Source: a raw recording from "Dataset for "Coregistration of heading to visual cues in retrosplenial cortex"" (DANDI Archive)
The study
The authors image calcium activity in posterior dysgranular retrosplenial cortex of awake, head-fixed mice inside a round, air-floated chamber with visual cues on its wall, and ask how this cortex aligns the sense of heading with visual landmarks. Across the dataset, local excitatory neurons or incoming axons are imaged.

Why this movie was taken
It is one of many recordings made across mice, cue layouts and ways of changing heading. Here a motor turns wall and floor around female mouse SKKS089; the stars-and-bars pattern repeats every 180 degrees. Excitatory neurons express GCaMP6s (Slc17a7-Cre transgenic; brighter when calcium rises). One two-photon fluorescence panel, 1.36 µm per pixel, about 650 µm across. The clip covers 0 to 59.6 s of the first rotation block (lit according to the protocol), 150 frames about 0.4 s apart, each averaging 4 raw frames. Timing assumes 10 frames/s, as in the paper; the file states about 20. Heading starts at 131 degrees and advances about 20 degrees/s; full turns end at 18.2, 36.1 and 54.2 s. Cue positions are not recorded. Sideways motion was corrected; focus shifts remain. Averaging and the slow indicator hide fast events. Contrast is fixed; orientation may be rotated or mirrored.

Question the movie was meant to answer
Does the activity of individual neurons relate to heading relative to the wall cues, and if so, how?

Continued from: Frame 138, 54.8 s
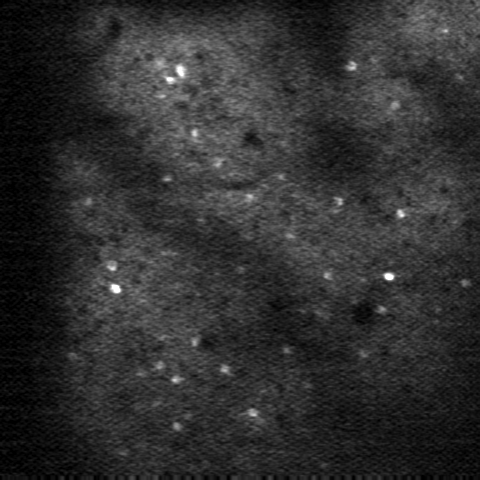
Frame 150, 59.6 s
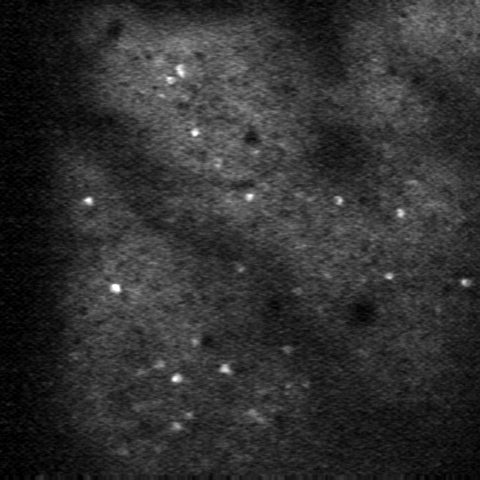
As heading advances from about 143 to 239 degrees, most excitatory neurons dim together and then recover, with a few following their own course. By 57.2 s one persistently bright lower-left cell and most somata have nearly faded, yet they return by 58.0 s. That is quick for calcium clearance followed by new spiking, so a depth shift probably dominates.

The neuron above the round vessel gap stays bright through the dip and weakens as others recover, fitting a spike burst ending and calcium clearing. A neuron below the upper-left pair rises from 57.2 s, before the recovery, and is still bright at the end, so it probably fired on its own. The left-hand and right-edge neurons appear with the recovery but outlast it. The mid-field cell beneath the curved vessel shadow returns with them, dips and brightens again by 59.6 s; new spiking probably adds to these.

The ring-shaped neuron below the large dark patch disappears and returns by 58.4 s, near 217 degrees, which is not close to its earlier headings or their opposites. Unless focus hid it, this weakens its link to the repeating view.

Across three turns, individual activity is clear, but neither heading nor view tuning is established. That would need depth-checked traces and more turns.

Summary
Excitatory neurons of this retrosplenial cortex can combine visual landmarks with head-direction signals from the thalamus; that is known from other work (PMC10932540). With the head fixed, turning the wall changes heading without vestibular rotation signals. GCaMP6s reports spike-driven calcium, smoothed over a second or more.

Activity was sparse and moved between neurons over three turns. A close pair was bright at 0 s and faded by 4 s; its larger cell returned at 19.6 s. The cell beside the round vessel gap was bright at 0.4 to 2.4 s, 5 to 10 s, around 19 s and from 43.6 to 57 s. A mid-field neuron was bright from 30.4 to 35 s, its ring-shaped neighbour by 34.0 and again by 40.4 s, and an upper-right neuron by 50.4 s. The larger upper-left cell was bright most of the time, with gaps near 14.4, 27.6 and 36 s. Individual time courses, opposite to their neighbours', suggest separate spiking.

Many neurons also brightened together near 5.2, 16.8, 19.6, 29.6 to 30.0, 32, 43.6, 52.0 and 58 s. Depth shifts probably contributed, perhaps with shared firing during movement or arousal.

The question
The movie does not establish a relation to heading, though it shows individual activity that could be tested for one. The strongest negative evidence is at the starting heading. The vessel-gap cell and the larger cell of the close pair were bright there or shortly after in the first two passes, but dark in the third, near 36 to 39 s. The mid-field neuron was strong at 17 to 100 degrees in the second turn, silent there in the first and only modest in the third. The upper-right neuron responded in one turn only. Across about 250 candidate spots, activity in different turns agreed only slightly better at matched headings (mean correlation 0.05) than half a turn apart (0.01), and most of that small excess disappeared once the main shared fluctuations were removed. In a second mouse with the same wall pattern, agreement was higher (0.14 against −0.09), though it too depended on how shared activity was removed. Weak positive hints remain: one upper-right neuron was active near 37 and 54 s, and a neuron below mid-field near 43 and 51 s. In rats, some retrosplenial neurons do take two opposite preferred directions in a twofold-symmetric space (PMC9761682), so view tuning is plausible, but three turns and depth shifts leave it open.

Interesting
1. The larger cell of the close pair is bright at 0 s and one turn later, then not again; its smaller partner never clearly returns. It could prefer this heading and drift or leave focus, or signal rotation onset and then join a shared event. I am confident it returned at 19.6 s, but unsure why, because many cells brightened then. More turns, a stationary baseline and depth checks would test this.

2. Shared brightenings come at irregular headings. They could be movement- or arousal-linked firing that adds to heading signals, or brain motion alone. Three other recordings of this dataset had no comparably abrupt joint jump, so they are not a necessary product of rotation. Motion contributing is likely; shared firing is uncertain. Pupil and paw tracking, with a calcium-insensitive second label imaged across several depths, would separate them.

3. Two lower-left neurons stay visible in most frames, often as filled somata, while others show dark nuclei. They could fire persistently, or hold excess indicator that has entered the nucleus. Confidence is low, since a section that misses the nucleus also looks filled. Depth stacks, then cell-attached recording of their spikes, would decide.

